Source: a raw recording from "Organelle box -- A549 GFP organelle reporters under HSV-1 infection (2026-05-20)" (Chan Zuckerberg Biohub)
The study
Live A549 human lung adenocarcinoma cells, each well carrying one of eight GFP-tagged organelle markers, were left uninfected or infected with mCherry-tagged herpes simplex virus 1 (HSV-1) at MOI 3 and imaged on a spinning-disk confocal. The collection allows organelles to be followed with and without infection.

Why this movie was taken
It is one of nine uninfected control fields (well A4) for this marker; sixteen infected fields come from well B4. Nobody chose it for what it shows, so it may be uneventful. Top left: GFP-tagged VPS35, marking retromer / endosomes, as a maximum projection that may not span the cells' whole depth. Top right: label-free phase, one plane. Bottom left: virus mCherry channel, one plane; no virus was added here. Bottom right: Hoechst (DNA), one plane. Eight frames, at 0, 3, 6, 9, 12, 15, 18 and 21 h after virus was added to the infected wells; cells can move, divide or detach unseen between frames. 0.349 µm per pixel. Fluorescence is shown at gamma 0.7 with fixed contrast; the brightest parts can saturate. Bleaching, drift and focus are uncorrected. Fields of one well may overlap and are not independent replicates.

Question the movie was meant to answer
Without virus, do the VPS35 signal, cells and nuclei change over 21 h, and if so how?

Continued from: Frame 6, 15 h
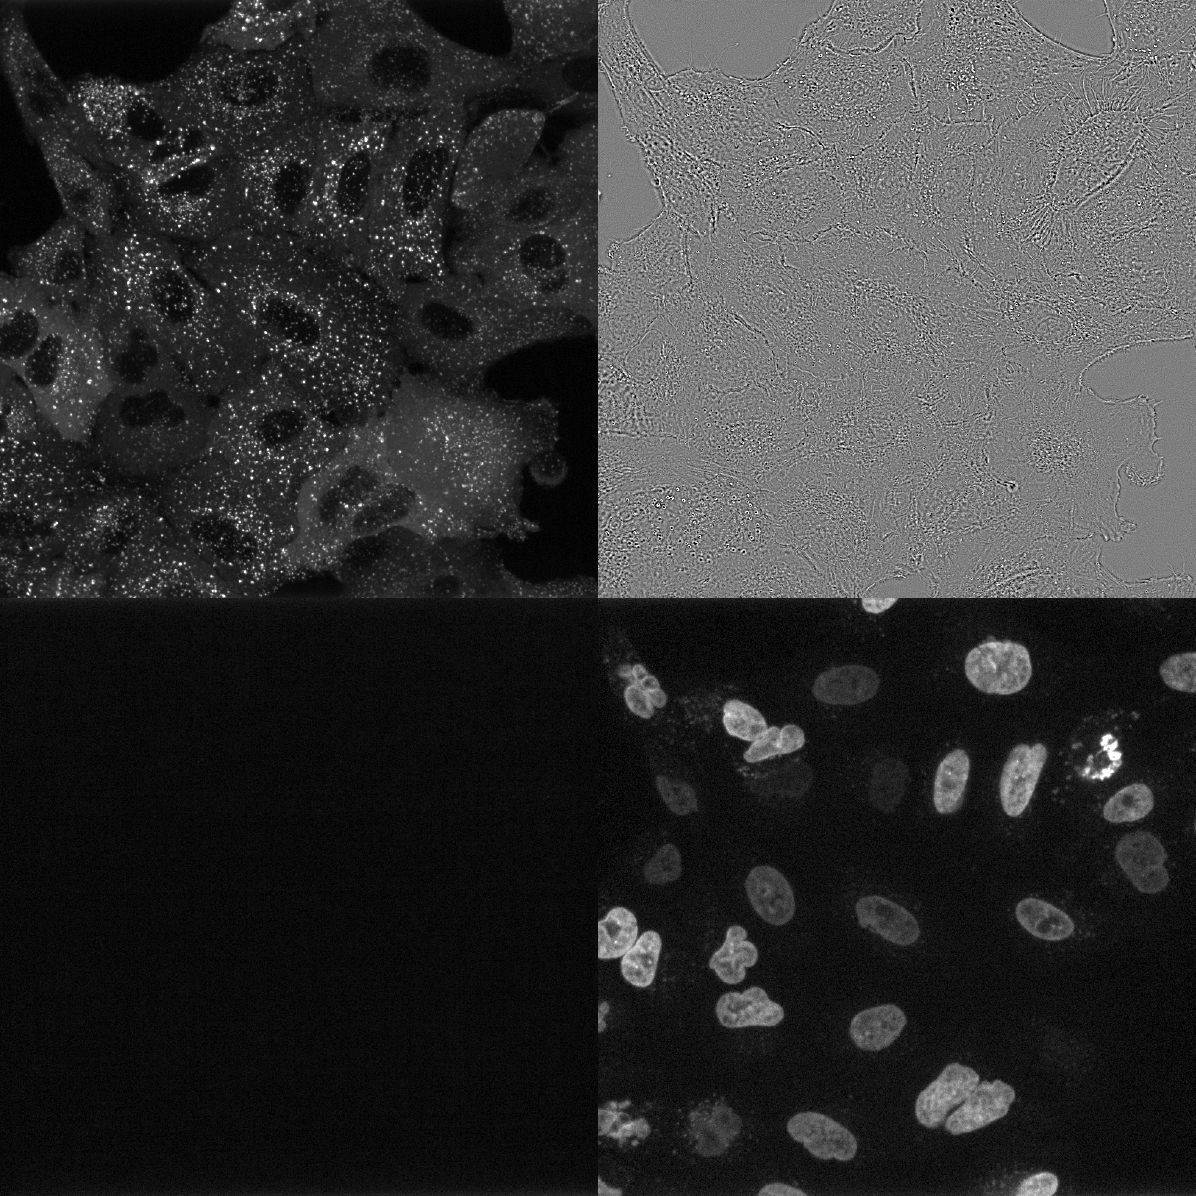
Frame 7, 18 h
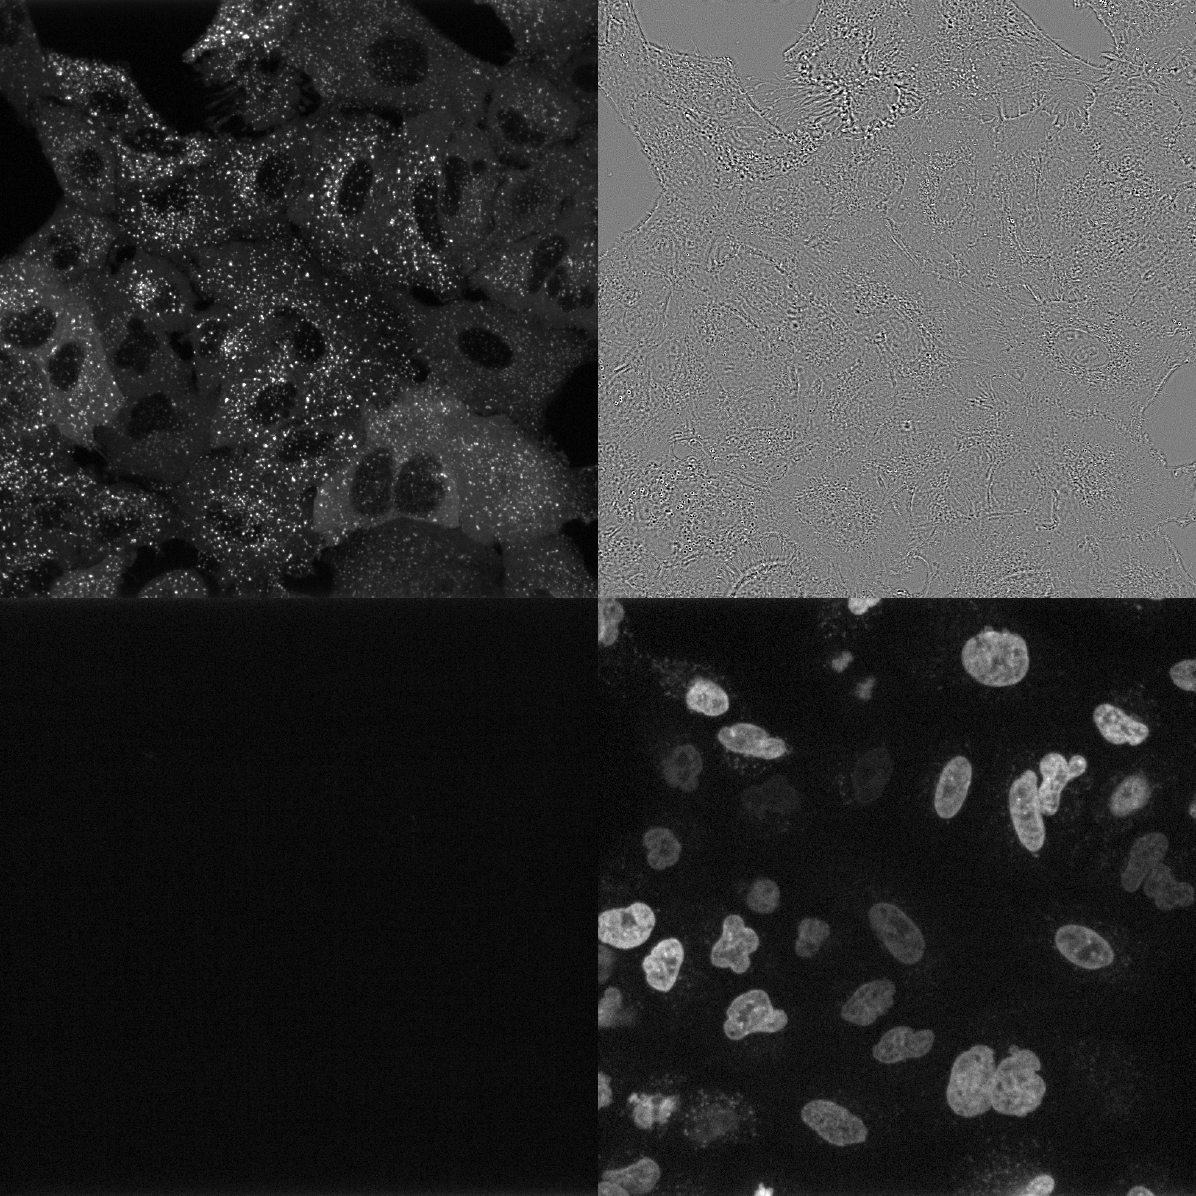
Cell division dominates this interval, and retromer-bearing endosomes persist through it. The prometaphase cell has most likely completed mitosis: two bright, decondensed, lobed nuclei lie on either side of where its chromosomes were, dark nuclear outlines have returned in the VPS35 haze, and the cytoplasm has re-spread. Envelope re-formation and re-adhesion again fit within 3 h, and lobed early-G1 nuclei now look common here. Two other interphase nuclei in the middle of the sheet are each replaced by a smaller pair sharing its Hoechst signal about equally, probably unseen divisions; one of these small cells has a tight VPS35 cluster beside its nucleus, perhaps endosomes regrouping around the centrosome.

At the upper free edge, another cell has rounded up on retraction fibres, and two small DNA masses about 13 µm apart replace its dim oval nucleus while VPS35 puncta remain around them. Late mitosis seems likelier than death, though one plane leaves this open.

The hazy cell's two nuclei remain pressed together in one part of its territory, while a step in VPS35 haze and an edge in phase now partly border the part without a nucleus. A binucleate daughter beside an anucleate one fits better than a single undivided cell. Together they keep spreading, narrowing the open gap. mCherry remains empty.

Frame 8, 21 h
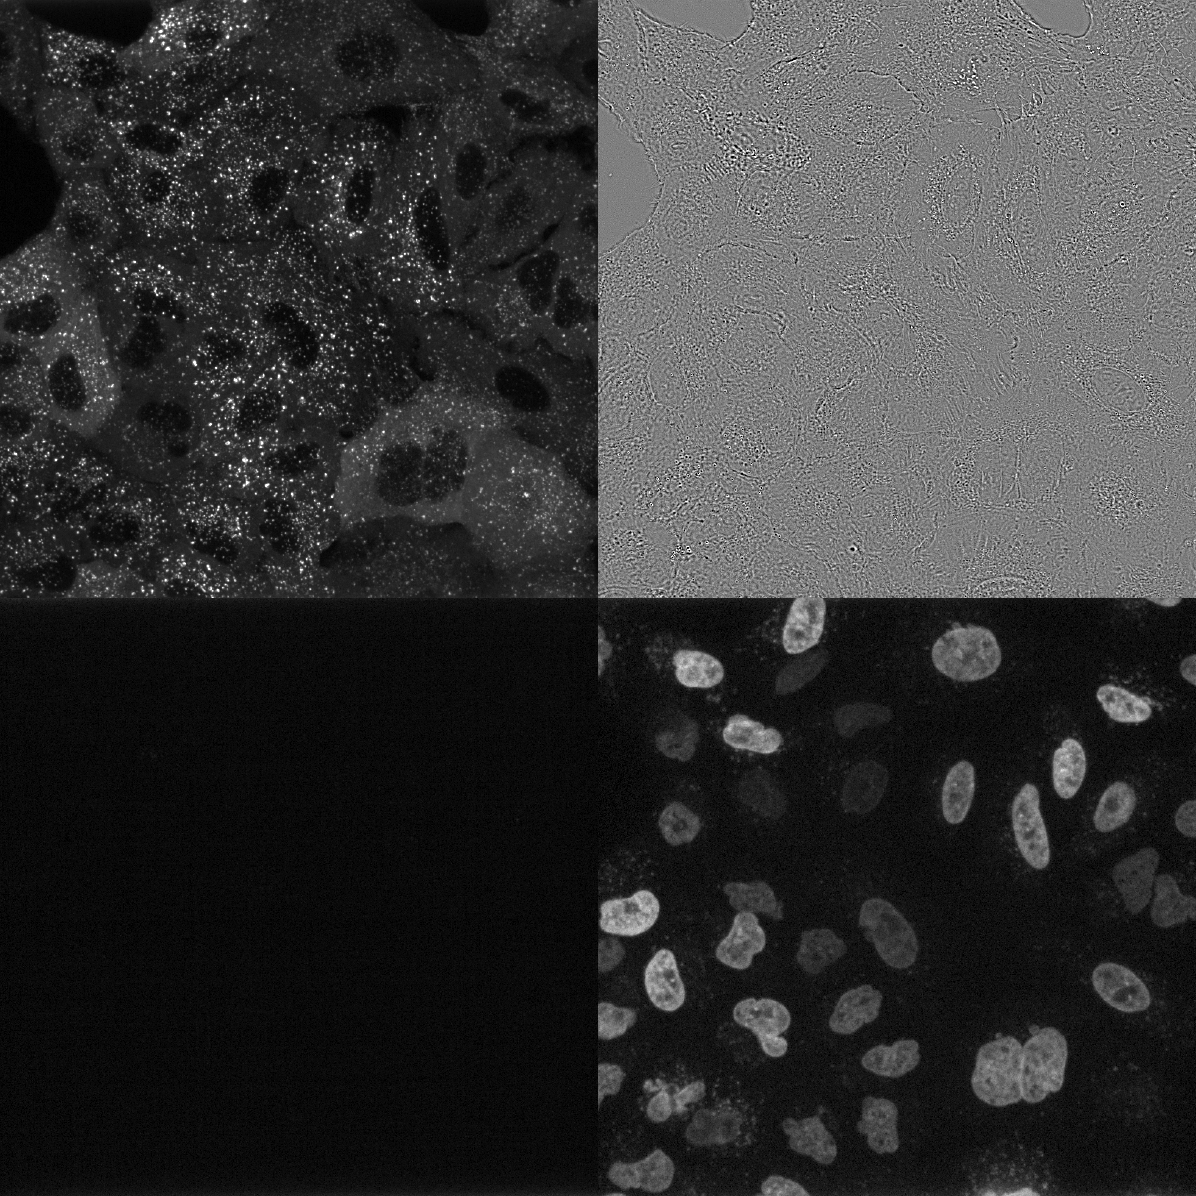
Mitotic exit and spreading carry the sheet toward confluence. The cell rounded at the upper free edge has almost certainly divided: two dim, decondensed nuclei replace its paired DNA masses, and spread cells have advanced into the open substrate, arguing against death. Lower in the sheet, a smooth oval nucleus is replaced by two smaller, irregular ones, probably another unseen division.

The small mid-sheet pair's nuclei have enlarged, and the tight VPS35 cluster has dispersed into scattered puncta, fitting endosomes spreading back along microtubules in early G1. In the right of the sheet, a strongly lobed nucleus from the recent division is now a smooth oval, so post-mitotic lobing can reverse within 3 h, while a fragmented nucleus low in the sheet keeps its separate lobes.

The hazy cell's two abutting nuclei stay together, and a curved border now clearly divides their cytoplasm from the neighbouring hazy body. That body still shows no nuclear outline but holds its own VPS35 cluster, strengthening the case for a binucleate and an anucleate product of one division. The gap to its right has closed.

Over 21 h, retromer stays broadly endosomal while division, migration and nuclear reshaping change the cells. mCherry remains empty.

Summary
VPS35, the retromer scaffold, is known from other work to be recruited to endosomes, where retromer sorts membrane proteins (PMC6031384). In these uninfected A549 cells it stayed as bright puncta, presumably endosomes, over a nucleus-excluding haze from 0 to 21 h. Around it, cells migrated and divided: islands merged along the left by 9 h and formed a nearly closed sheet by 21 h, cell cover rising from about 60% to 96% of the field. Visible nuclei rose from about 25 to just over 40, through division and probably some migration.

One prometaphase-like cell at 6 h became two lobed daughters by 9 h. A large hazy cell rounded by 12 h and re-spread by 15 h with both nuclei on one side of a seam. Another condensed its chromosomes at 15 h and had probably divided by 18 h, and an upper-edge cell finished dividing by 21 h. Further nuclei were replaced by smaller pairs between frames. Nuclear outlines vanished from the haze in flattened mitotic cells and returned with the re-formed envelopes. I saw no clear death.

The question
Yes, the cells and nuclei change greatly, through spreading, migration, division and reshaping; compare 0 and 21 h, with mitoses at 6, 12 and 15 h. Retromer's overall pattern changes little. Puncta hold 28–30% of cellular VPS35 signal throughout; their density eases from about 98 to 89 per 1000 µm² of cell area and the haze falls by about a quarter. Two other uninfected fields drift similarly, so thinning, bleaching, expression or focus could contribute. In one infected field the same measure falls from about 86 to 26 per 1000 µm². The mCherry channel stays empty.

The movie answers clearly for cells and nuclei and, at the level of whole-field pattern, for VPS35; 3 h gaps still miss endosome dynamics. Rounding, lobed nuclei and clustered endosomes cannot alone be called HSV-1 effects.

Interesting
1. Retromer puncta seem to relocate in mitosis rather than disappear. The 15 h prometaphase cell has roughly as many puncta per area as at 12 h, but they sit at its rim, and the rounded cell at 12 h keeps its density. In other work, RAB5 endosomes cluster at spindle poles at mitotic onset (PMC6163544). Low to moderate confidence, as outlines were drawn by hand and cell thickness changes; test with minute-scale z-stacks, a second endosome marker and VPS35 FRAP.

2. The hazy cell may have divided its cytoplasm without sharing its nuclei. Two abutting nuclei, together holding about the parent's Hoechst signal, lie on one side of a border; the other side has no nuclear outline but an organelle-rich patch and VPS35 cluster 36–38 µm away. A binucleate and an anucleate product is moderately supported; overlapping cells or an undivided cell with a fold are alternatives. Test with membrane, centrosome and midbody labels.

3. Nuclear lobing has several fates. The 9 h daughters stay lobed, while one daughter of the 15 h mitosis smooths between 18 and 21 h. The upper-left rosette is followed convincingly to 15 h, then its cell moves to the edge of view; the fragmented nucleus low in the sheet at 21 h is another cell. Segregation errors, squeezing or light stress could contribute: strong illumination delays chromosome alignment in other human cells (PMC10620154). Test with lamin and H2B imaging, with dye-free, low-light controls.

